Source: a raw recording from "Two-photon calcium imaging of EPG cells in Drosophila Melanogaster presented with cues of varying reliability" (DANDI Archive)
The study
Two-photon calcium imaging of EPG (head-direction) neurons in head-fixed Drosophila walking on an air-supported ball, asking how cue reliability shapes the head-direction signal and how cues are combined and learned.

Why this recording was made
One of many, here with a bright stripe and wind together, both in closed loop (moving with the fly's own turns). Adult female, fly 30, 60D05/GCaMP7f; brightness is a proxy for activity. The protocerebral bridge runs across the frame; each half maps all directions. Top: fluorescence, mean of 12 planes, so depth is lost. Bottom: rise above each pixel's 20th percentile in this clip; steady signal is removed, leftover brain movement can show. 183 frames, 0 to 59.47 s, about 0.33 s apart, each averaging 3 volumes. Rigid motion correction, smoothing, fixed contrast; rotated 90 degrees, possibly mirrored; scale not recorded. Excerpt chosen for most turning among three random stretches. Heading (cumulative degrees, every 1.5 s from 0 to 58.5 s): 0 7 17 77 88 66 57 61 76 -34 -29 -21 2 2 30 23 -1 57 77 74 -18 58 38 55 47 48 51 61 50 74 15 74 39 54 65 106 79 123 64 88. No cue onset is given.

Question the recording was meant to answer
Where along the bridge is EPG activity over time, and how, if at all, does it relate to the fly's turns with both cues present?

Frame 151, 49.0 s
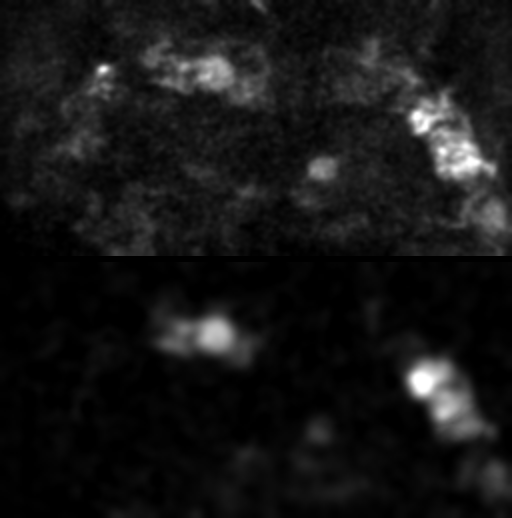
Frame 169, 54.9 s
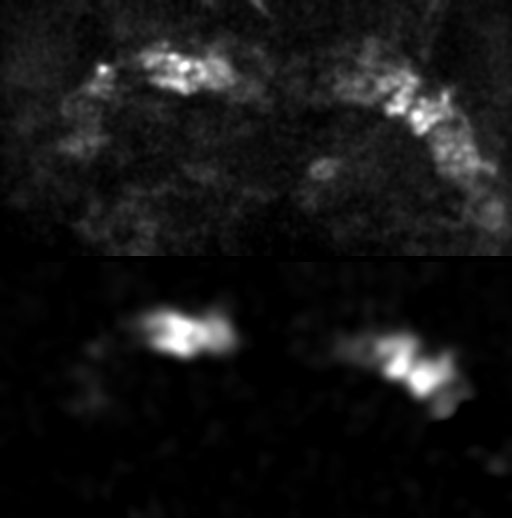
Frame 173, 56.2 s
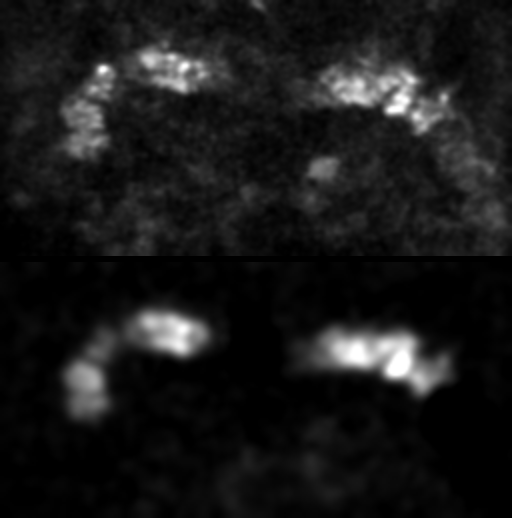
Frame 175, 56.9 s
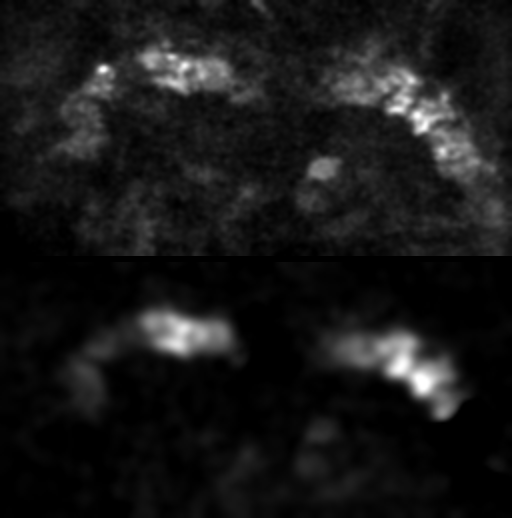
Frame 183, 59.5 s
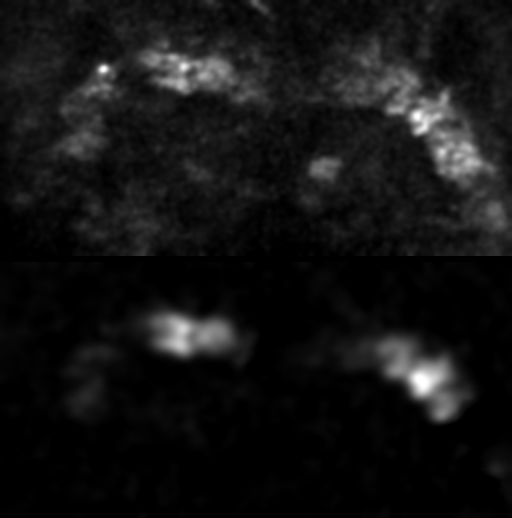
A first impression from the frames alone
EPG bump overshoots at the largest turn and settles with a shifted offset. Frames: both copies reach their most forward place at 56.2 s, 0.7 s after the largest sampled heading (123 degrees). They slip back and settle at 59.5 s with EPGs nearer the midline active and the outermost quiet, unlike 6.2 s, although heading is near 88 degrees both times. Established: the offset between bump and cues can shift when cue and self-motion signals disagree or the inputs remap. Inference: a fast sweep may have carried the bump past the cue-defined position, leaving it up to about a glomerulus ahead without full correction for about 3 s. Stripe and wind both present should favour correction, so a lasting shift would be notable. An unsampled turn remains a strong alternative.

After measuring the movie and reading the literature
Compass signal sits slightly ahead after big turn
After its furthest swing, the fly's internal compass signal came back less far than earlier moments at the same heading predict, but no overshoot was shown and offset changes this size also occur in the dataset's other recordings.

The test against the overshoot comes first. In this clip heading changes by 45 degrees or more between samples on 8 occasions. The bump's error moved ahead in the direction of the turn on 0 of 8, and never ended 15 degrees or more ahead. Across five other movies it moved ahead on 19 of 40, as expected without a consistent overshoot. The forward sweep of interest, 44 degrees and just below the cut, changed the error by -3. Whether the peak at 56.2 s itself overshot cannot be tested, because no heading was supplied there.

EPG neurons carry the fly's compass as a bump of activity copied in each half of the protocerebral bridge. Both copies do swing furthest at 56.2 s, return to a minimum at 58.2 s and settle further along than before at similar heading. At heading 88 the difference between 58.5 and 6.0 s is 24-26 phase degrees, about half a glomerulus. At 58.5 s the bump is ahead of 7 of 7 earlier samples with heading 74-90. At 57.0 s it is ahead of 7 of 7 matched samples at lags up to 0.75 s, but only 5 of 7 at 1.2 s.

Against calibration, the 57.0 s error is 38-46 degrees with noise SD about 8-12; at 58.5 s it is 14-32 degrees depending on fit, between ordinary and clearly raised. Within this clip 57.0 s is the largest of 40 errors and the lead is unusually sustained: 3 of 39 neighbouring pairs average 20 degrees or more, two of them here. That speaks against pure noise, so I accept a small lead at the end.

Its likeliest origin is a bump that returned incompletely, plus wander and missed turns. Across all 8 large turns the error moved behind the turn, including the return at 57.0 s; coarse heading samples could produce part of this bias. At 8.5 s the bump also went beyond both neighbouring heading samples and then returned. Offset changes of 25 degrees in 3 s occur in 7 of 38 pairs here and 8 to 19 of 38 in five others, two poorly decoded.

The cause is untested. Image averaging should not create the equal-heading difference, but heading every 1.5 s and the early end of the clip can create the apparent overshoot and persistence. The nearest paper opened is the source, PMC12321575, which measures offset spread and change over blocks; PMC5440168 reports drift and shifts in darkness. What remains new is one brief event in one fly. Commitment: incomplete return plus ordinary wander about 70%, true overshoot about 8%.

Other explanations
1. True overshoot of the cue-defined position (about 8%). For: error appears after the largest excursion, in both halves. Against: 0 of 8 turns; forward sweep changed error by -3; peak has no concurrent heading.
2. Only unsampled heading or lag, no real offset (about 12%). For: swings up to 110 degrees between samples; at lags of 0.9-1.2 s one or two earlier matched samples are as far along as 57.0 s. Against: 58.5 s has its own sample and stays ahead at every lag tested, 0-0.9 s.
3. Calcium persistence alone (about 4%). Against: the bump moved at 229-265 deg/s at 13.1 and 29.1 s, and it rises again at 58.5 s.
4. Lasting remap of stripe or wind input (about 4%). The raw volumes place the clip 195-254 s into this two-cue recording, when offsets might still be settling (inference). Three seconds cannot test it.
5. Brain movement or decoding artefact (about 2%). Against: drift under 0.4 px; both halves and both normalisations agree in sign.

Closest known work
PMC12321575 (opened, passages; source and nearest): same preparation and cues; offset spread and offset change between blocks. Differs: statistics over blocks, no single-turn analysis in the passages read. Left as new: only one short event in one fly, not an established effect.
PMC5440168 (opened, passages): EPG bump tracks heading, with drift and larger low-frequency shifts in darkness; in its model, error is influenced by neural time delays. Differs: no wind.
PMC9286743 (opened, passages): ring-attractor model with velocity gain and a speed limit set by synaptic delays; a model, not this event.
PMC12724720 (opened, passages): bump-cue offset is consistent with a cue and highly variable in darkness; session measures.
PMC10060160 (not opened, abstract only): drift and reorientation in head-direction populations.
PMC4704792 (tried, not in the open collection).

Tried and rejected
My first draft said the 57.0 s lead held at any lag up to 1.2 s; a check shows it does not beyond 0.75 s, so that claim was narrowed. It also gave overshoot 15%; the turn-by-turn test lowered it.
Z-scored decoding gave late errors up to +107 and was not used: it over-weights rarely active glomeruli. Raw offset without a fitted slope makes high headings look ahead. Quadratic calibration extrapolates badly above 90 degrees. Gain fitting does not remove all early errors (16.5 to 21 s: -11 to -28).
In rec_15981949 and rec_15981948 decoded offset shifts by hundreds of degrees (r = 0.25 and 0.63); unwrapping errors may contribute, so those two carry little weight. Spines in all movies were hand-placed. In rec_15982000 an offset near -47 at 49.5-51 s returned to -5 by 52.5 s.
Processing: the mean of 12 planes and 3-volume averaging blur position and time but should not give equal headings a different phase at 58.5-59.5 s (inference). Heading every 1.5 s and a clip ending 3 s after the peak can make the overshoot and 'lasting' shift appear. The excerpt was picked for most turning, which favours such events.

